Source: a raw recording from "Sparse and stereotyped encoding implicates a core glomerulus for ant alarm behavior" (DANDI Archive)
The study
The authors image odour-evoked calcium signals in the antennal lobe, the brain's first smell centre, of living clonal raider ants (Ooceraea biroi). They ask how alarm pheromones and general odorants are represented across its glomeruli, and how alike this is between individuals.

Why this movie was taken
It is one of many recordings, from the general odorant set; paraffin oil is the negative control. A 60-day-old adult worker (ie1-DsRed, ObirOrco-QF2, 15xQUAS-GCaMP6s) received 48% ethylpyrazine from 2.3 to 7.3 s. GCaMP6s in olfactory sensory neuron axons brightens as calcium rises. Right antennal lobe; up is lateral, right anterior, though the picture may be rotated or mirrored. Left panel: fluorescence, with dim planes brightened. Right panel: largest dF/F among the planes against the first two volumes; falls are not shown, and movement or depth drift can cause speckle, patches or bright edges. Each frame is a maximum projection of 8 of 33 two-photon planes (35-140 µm deep, 15 µm apart), so depth is lost and structures between planes may be missed. 40 frames, about 1.2 s apart, 0-47.18 s; 0.385 µm per pixel. Sideways shifts were corrected, bleaching was not; contrast is set per movie.

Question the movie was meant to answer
Does fluorescence in the antennal lobe change around the ethylpyrazine stimulus and, if so, where, when and for how long?

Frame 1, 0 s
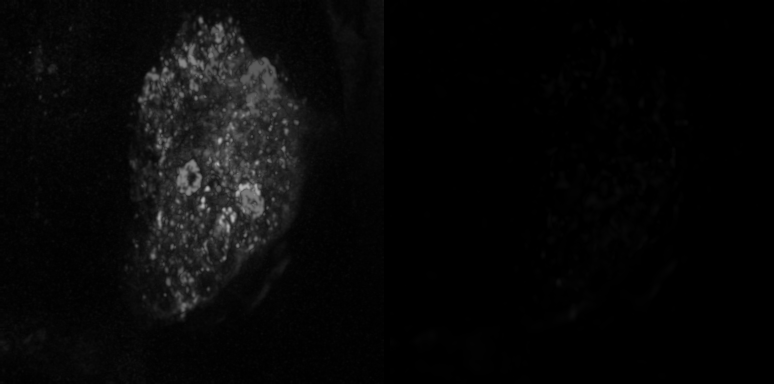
The antennal lobe is at rest, about two seconds before ethylpyrazine arrives. Olfactory sensory neurons in the antenna send their axons here. Those that share a receptor generally converge on one glomerulus, where they synapse onto projection neurons and local interneurons; work in this species counts about 500 glomeruli. When an odorant opens the receptor-Orco channels, the neurons fire, calcium enters their terminals and GCaMP6s brightens. Because Orco drives the sensor, the signal reports sensory input rather than the lobe's output. The experiment asks which glomeruli ethylpyrazine recruits, and for how long.

The labelled axons already outline the lobe through their resting fluorescence. A few glomeruli stand out as rounded bodies, and one forms a ring around a dim centre, probably because its sensory terminals pack the outer shell, as in other Hymenoptera. Many small bright puncta crowd the rest of the lobe; they may be axonal swellings or GCaMP aggregates, so resting brightness need not mean activity. Most other glomeruli blend together in the projection. The dF/F map is nearly blank, with only faint scattered texture and no glomerulus-shaped signal. This volume helps set the baseline, so that blankness is largely expected and cannot rule out steady spontaneous firing.

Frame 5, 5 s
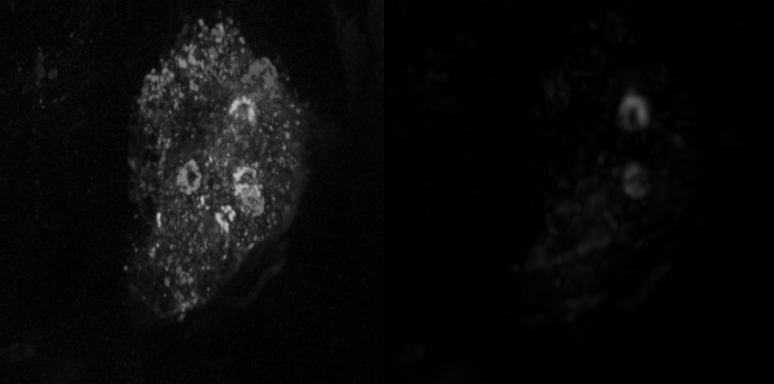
Ethylpyrazine is now recruiting a small, specific set of olfactory sensory neurons. By 3.6 s, just over a second after odour onset, a faint ring of GCaMP6s signal appears in a glomerulus bordering the bright rounded one. By 4.8 s it is clearer, and a second glomerulus some distance away, barely above background one volume earlier, has become the strongest responder. Odour travel, calcium build-up and slow volume sampling could all contribute to this stagger, so it need not mean different neural latencies.

Both responders brighten around a dim centre, which supports the idea that sensory terminals pack the outer shell. The glomeruli that were bright at rest show little dF/F, but parts of them already sit at the recording's ceiling before the odour, so their axons could be responding without any rise being recorded. A clustered structure nearby also looks brighter, but it varied before the odour and has only weak dF/F; like the diffuse haze around it, it may reflect depth drift.

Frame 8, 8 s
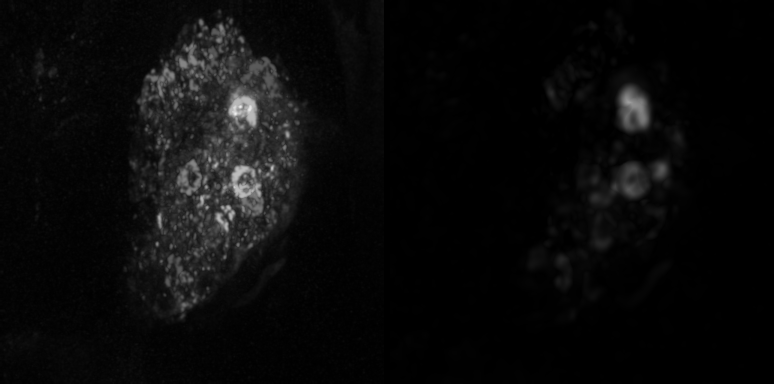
The recruited sensory neurons are still accumulating calcium, and the response now spreads beyond the first two glomeruli. The strongest responder brightens in every volume, and by 7.3 s its arch-shaped signal has become a fuller body with an added lobe on one side. That lobe could be terminals deeper in the same glomerulus or a neighbouring glomerulus at another depth, since the projection merges them. From 7.3 s parts of the arch reach the recording's ceiling, so further rises there are hidden. The second responder strengthens more slowly and keeps its rim. Beside it, a small third site emerges faintly at 6 s and is distinct by 7.3 s, probably a later or less sensitive input.

On the other side of the second responder, a chain of weaker sites also builds up, the nearest from about +25% at 4.8 s to about +135% at 8.5 s. The tissue's fine texture barely changes over these volumes, so a real calcium rise is likelier than drift; these could be small glomeruli or strands of sensory axon.

At 8.5 s, over a second after the odour command ended, none of these signals has begun to fall. Lingering odour and continued firing probably contribute; slow GCaMP6s decay alone would explain persistence better than further rise. Most of the lobe stays quiet, so recruitment remains sparse.

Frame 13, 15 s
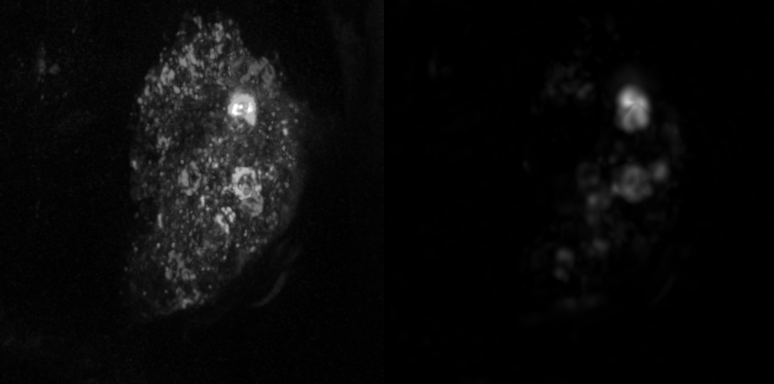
The strongly recruited sensory neurons hold their calcium high for about seven seconds after the odour command ended. The strongest glomerulus does not decay: it brightens further, mainly at one end, until about 13 s, then dips slightly. Much of its arch is at the recording's ceiling, so its true rise may be larger and longer. GCaMP6s decay alone should have dimmed it by now, so its axons probably still receive drive, either from odour lingering around the antenna or from prolonged receptor firing after this concentrated stimulus. The second responder stays near its peak, about +150–160%, and the small third site, about as strong, dips at 14.5 s.

The chain of weaker sites beside the second responder is now established. Its two nearest members hold roughly +80–175% through these volumes, while a farther one flickers. Being as large as the third site and built up alongside it, the two steadier members are probably weaker odour inputs.

Depth drift now needs caution. A glomerulus that formed a bright ring at rest loses its sharp outline from about 13 s, and the strongest responder's open centre fills in, so part of its redistribution may reflect a shifted plane. The ring's outline also faded and returned between 2.4 and 4.8 s, which favours drift over inhibition or bleaching.

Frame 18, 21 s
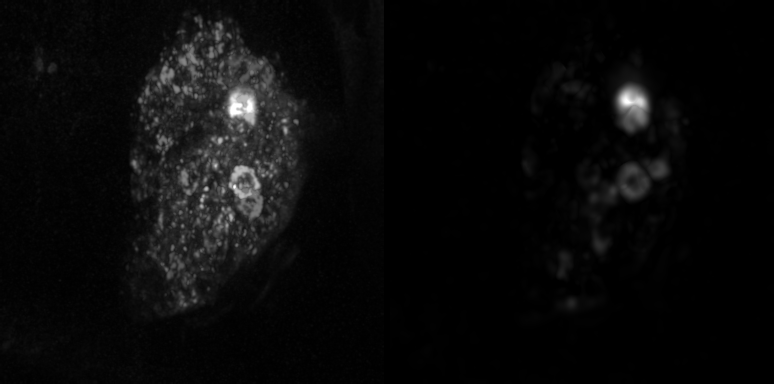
The strongly recruited sensory neurons still show high calcium about 13 seconds after the odour command ended. In the strongest responder, one end brightens further through 21 s while the other roughly holds, with a dark seam between them. Parts of the steadier end have reached the recording's ceiling and could not rise further, so their different courses are weak evidence for two glomeruli; the seam could equally be where signals from two imaged planes meet. The second responder stays near its peak, only slightly lower, its rim clearer around a darker centre.

The small third site is strong again by 17 s, then dims by about a quarter at 21 s. The nearest of the weaker sites beside the second responder still holds above +100%, while the next has begun to fade, so these less strongly driven inputs may be the first to recover.

Depth drift probably continues, because the clustered, weakly responding structure fades from the fluorescence view as the second responder's ring sharpens. The late rise may therefore be partly optical. Even so, several sites persisting together suggests lingering odour or prolonged receptor firing.

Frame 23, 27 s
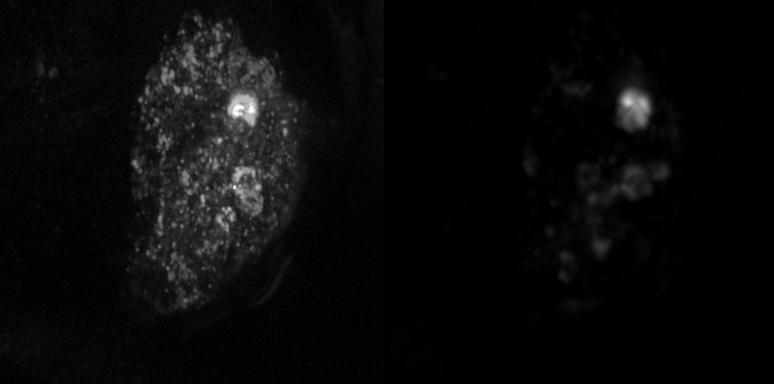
The less strongly driven sensory neurons probably begin a slow recovery here, with calcium still well above baseline about 19 seconds after the odour command ended. The second responder falls from about +140% to +105%, the small third site dims too, and the chain of weaker sites is lower than at its peak. In the strongest responder, the end that had kept brightening dims at 27 s, while the part across the seam, partly at the recording's ceiling, changes little. Because GCaMP6s normally clears within seconds, so gradual a decline suggests that drive to these axons is waning rather than stopping abruptly, probably as residual odour clears or receptors adapt.

Depth movement exaggerates part of this fall. When the clustered structure reappears at 23 and 27 s, the second responder's rim blurs; at 25 s the cluster fades and the rim sharpens again, so the drift is at least partly back-and-forth. Between the closely matching views at 21 and 25 s, the second responder still loses about a sixth of its dF/F and the third about a fifth, while the rest of the lobe dims by only a few per cent, so bleaching explains little. The strongest loses about a tenth, less than its change between views, so its recovery is unproven. A faint neighbouring patch strengthens at 27 s with this shift, so it is not firm evidence of late recruitment.

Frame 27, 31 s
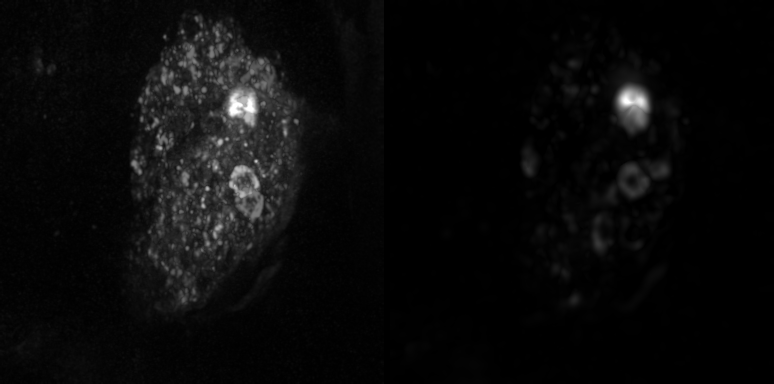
The sensory neurons feeding the strongest glomerulus still hold calcium high about 24 seconds after the odour command ended, while weaker inputs have partly recovered. In the strongest responder, the end that had dimmed by 27 s brightens again from 29 s, and the part across the seam holds. The second responder stays at about +100–110%, roughly a third below its peak. The small third site drops to about +70% at 30 s before partly returning at 31 s, and the nearer weak sites have faded much further. Since weaker sites fall while the strongest does not, drive to the axons is probably declining gradually, with the strongest input still strongly activated. The long plateau still favours continued drive, from lingering odour or prolonged receptor firing, over slow GCaMP6s decay.

The strongest responder's renewed brightening may be largely optical. The clustered structure vanishes at 28 s just as the second responder's rim sharpens, so the tissue has shifted in depth again. The glomerulus touching that responder is also sharply outlined with almost no dF/F, but it was at the recording's ceiling before the odour, so this says nothing about its tuning. A marginal patch and thin crescents strengthen at 31 s, but edge signals also appear outside the lobe, so movement explains them at least as well as late recruitment.

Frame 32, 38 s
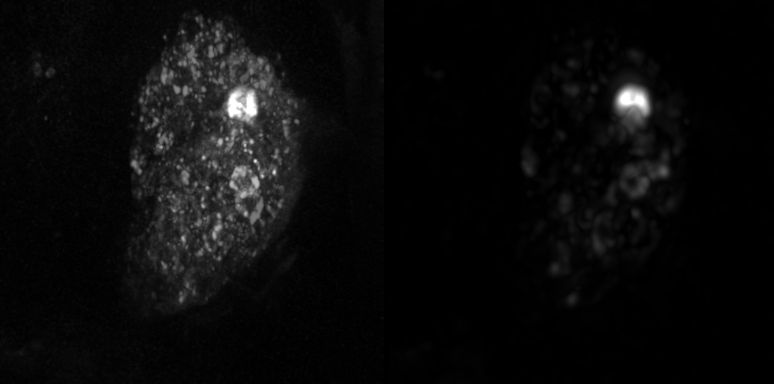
The sensory neurons feeding the strongest glomerulus still hold high calcium about 30 seconds after the odour command ended, so its response has clearly not recovered. Its two parts now diverge: the end that rebrightened earlier drops by about a quarter at 33 s, then becomes much brighter by 36–38 s, while the part across the seam fades. Separate glomeruli with different time courses could do this, but a depth shift is at least as likely. Over the same volumes the second responder's rim and its bright neighbour both lose their clean outlines, and weak speckle spreads through the lobe. The sharp seam could even be where signals from two planes meet.

The second responder neither falls nor rises steadily, staying near +95–113% despite its blurred rim. At 34 s, when the clustered structure is again in view much as at 13 s, it is about 40% weaker than it was then, which supports real partial recovery. The small third site strengthens at 33–34 s, then breaks up into spots as the tissue moves. Persistent drive remains the best guess for the strongest glomerulus, but its late rise is not good evidence of stronger firing.

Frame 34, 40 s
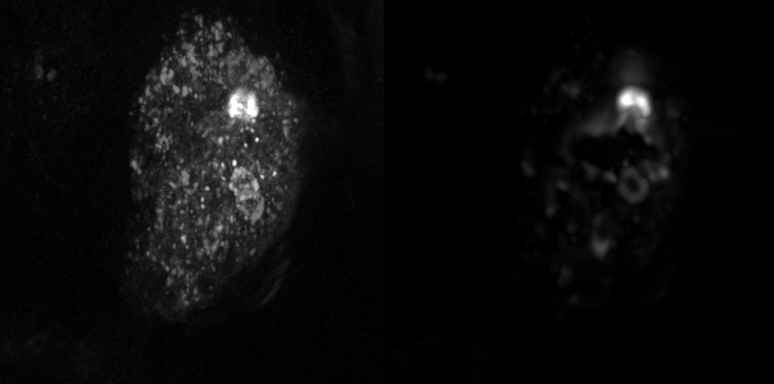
The recruited sensory neurons still hold calcium above baseline about 33 seconds after the odour command ended. The strongest glomerulus swells into a nearly uniform bright cap at 39 s, then returns within one volume to a dimmer, two-lobed arch, with some signal again across the seam. The cap looks uniform partly because much of it has reached the recording's and the map's ceilings, so its peak is underestimated. The second responder blurs at 39 s and regains a clean ring with a dark centre at 40 s, and the small third site persists beside it.

These shapes reverse together, as does the speckle across the lobe, so the tissue probably moved back toward its earlier depth. That strengthens the view that much of the 36–39 s rise was optical. With the ring sharp again, the second responder stands near +100%, well above baseline but about a third below its early peak, so its recovery is partial and slow.

The sudden diffuse haze between the two responders, with a blank area inside it, probably also comes from movement. The blank area could hide a real fall, such as inhibition, because decreases are not displayed. A crescent farther away brightens at 40 s too, but one volume during a shift is not evidence of late recruitment.

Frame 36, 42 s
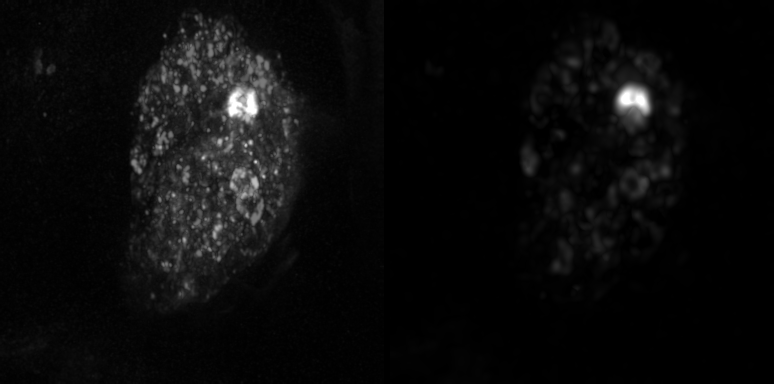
The sensory neurons feeding the strongest glomerulus still hold calcium high about 35 seconds after the odour command ended. Its two-lobed arch fills out and brightens from 40 to 42 s, and a weaker signal persists across the seam. The second responder keeps its clean ring at 41 s but dims at 42 s, while the small third site remains beside it, fading slightly.

The diffuse haze and the blank area inside it disappear within one volume. That supports brief tissue movement and makes the inhibition I raised less likely, though falls remain hidden. At 42 s many faint rings and crescents appear across the lobe at once while fluorescence texture shifts, as expected when glomerular rims move relative to their baseline positions. Widespread late recruitment is much less likely, and the second responder's dimming may also be partly optical. A patch at the lobe's margin grows over these volumes, but it strengthened during earlier shifts too, so it remains uncertain.

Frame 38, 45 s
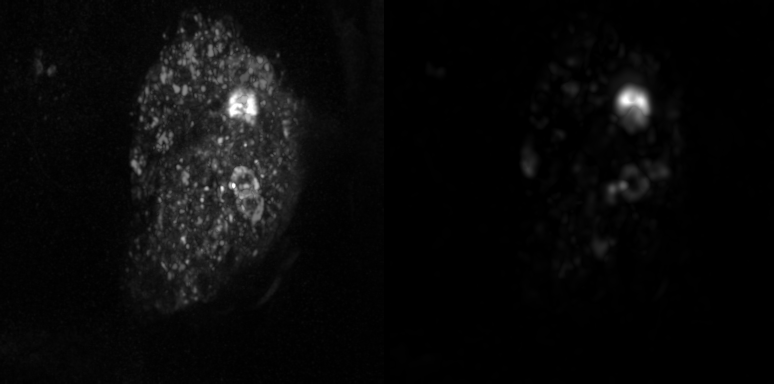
The sensory neurons feeding the strongest glomerulus still hold calcium well above baseline about 37 seconds after the odour command ended. Its arch stays bright at 44 s, then dims by about a sixth at 45 s while the part across the seam dims only slightly. A drop this size within one volume fits a small depth shift at least as well as the start of recovery, since similar dips have reversed before. The second responder keeps its ring and dark centre with little net change, and the small third site is weaker and more diffuse at 45 s.

The faint rings across the lobe fade over these two volumes, confirming that they were not lasting recruitment. Two small spots appear beside the second responder at 45 s, where bright puncta also become prominent in the fluorescence view, so puncta moving into the imaged planes probably explain them better than new firing. The marginal patch outlasts the rings but no longer grows; a weak response or a displaced lobe edge both remain possible.

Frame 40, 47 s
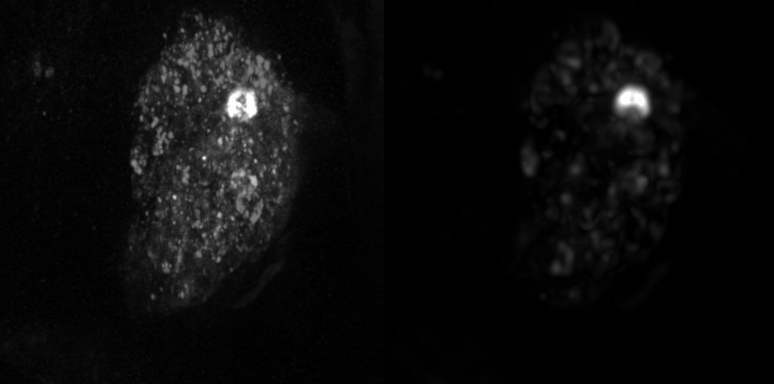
The sensory neurons feeding the strongest glomerulus still hold calcium high when recording ends, about 40 seconds after the odour command ended. Their arch stays bright at 46 s and becomes a fuller, brighter cap at 47 s, while the part across the seam fades. The second responder keeps its ring at 46 s, then breaks into a weak patch at 47 s. Its bright neighbour loses its clean outline too, and faint rings spread across the lobe, so the tissue has probably shifted in depth again; neither the brightening nor the ring's loss is good evidence of changed firing.

The marginal patch dims at 46 s and returns with the shift, making a displaced lobe edge likelier than a sustained response.

Overall, ethylpyrazine recruited two clear inputs and several weaker ones within seconds. The strongest never recovered on screen, whereas the second fell slowly by about 40% from its peak. Lingering odour or prolonged receptor firing remains the best guess; a paraffin-oil trial and a longer recording would test odour specificity and recovery.

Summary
In the ant antennal lobe, olfactory sensory neurons sharing a receptor generally converge on one glomerulus. GCaMP6s in their axons reports calcium entering as they fire, so this movie follows the lobe's sensory input, not its output. At 0 s, labelled axons outline the lobe and dF/F is nearly blank. Ethylpyrazine (2.3–7.3 s) recruits a sparse set: two glomeruli by 3.6–4.8 s, a small third site beside the second by 6–7.3 s, and a chain of weaker sites on its other side that builds up by about 10 s. The strongest keeps rising after the odour command ends and is still bright at 47 s; parts of it reach the recording's ceiling from 7.3 s, so its true size and course are partly hidden. The second peaks near +160% at 11–13 s and falls slowly to about +100% by 30 s, and the nearer weak sites fade further. The third fluctuates and becomes diffuse by 45 s. GCaMP6s decay alone cannot easily explain such persistence, so lingering odour or prolonged receptor firing probably sustains it. Repeated depth shifts, strongest after 36 s, distort shapes and amplitudes, so late changes in the strongest say little about firing.

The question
Yes for where and when; only partly for how long. Fluorescence clearly rises after odour onset: dF/F is nearly blank at 0 s, the first signals appear at 3.6–4.8 s, and the response is strong at 15 s. It is localised, with one dominant site, a ring-shaped second site, a small third site and several weaker ones beside that ring. A second ethylpyrazine trial in this ant shows the same two main glomeruli. In an ethanol trial they gained little, but they were already bright before ethanol, so that is a limited control. The strongest lasts at least 40 s beyond the odour command. The second lasts at least until about 46 s but falls; at 34 s, in a view much like that at 13 s, it is about 40% weaker. Full duration is unknown because recording ends before recovery. The marginal patch is unresolved. Glomeruli already at the recording's ceiling at rest cannot be scored, and hidden decreases, unsampled depths and the lack of a paraffin-oil trial here limit claims about inhibition, total glomerulus number and odour specificity.

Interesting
1. The strongest sensory axons hold calcium high long after the odour command. Persistence is fairly certain; its cause is not. In this ant's ethanol trial, both main glomeruli start bright and fade over 47 s, as if still recovering from an earlier stimulus, though the order of trials is not given. In flies, intense odour pulses leave sensory neurons firing for seconds, and lingering odour could not be excluded there either [PMC4994068]. Measuring odour at the antenna with a photoionisation detector, recording from antennal sensilla, and lowering the dose would separate these.

2. The two main glomeruli follow different courses: the second declines from about 13 s while the strongest keeps climbing, and the second ethylpyrazine trial repeats this. Their receptors may differ in sensitivity or adaptation, so that waning odour releases one first. I am fairly confident in the second's decline, but only moderately in the strongest's late climb, because depth drift and clipping affect it. Three-dimensional registration, lower laser power and a dose series would test it.

3. Several glomeruli bright at rest show almost no dF/F, including one touching the second responder. It is tempting to call them unresponsive, but parts of them are at the recording's ceiling before the odour, so they may be quiet, or responding unseen. Another, ringed at rest, loses its outline from about 13 s, yet it also faded and returned before 5 s and is clearer again at 34 s, which points to depth movement; confidence in suppression is very low. Unsaturated imaging with signed dF/F, and an odour panel with registered glomeruli, would settle both.

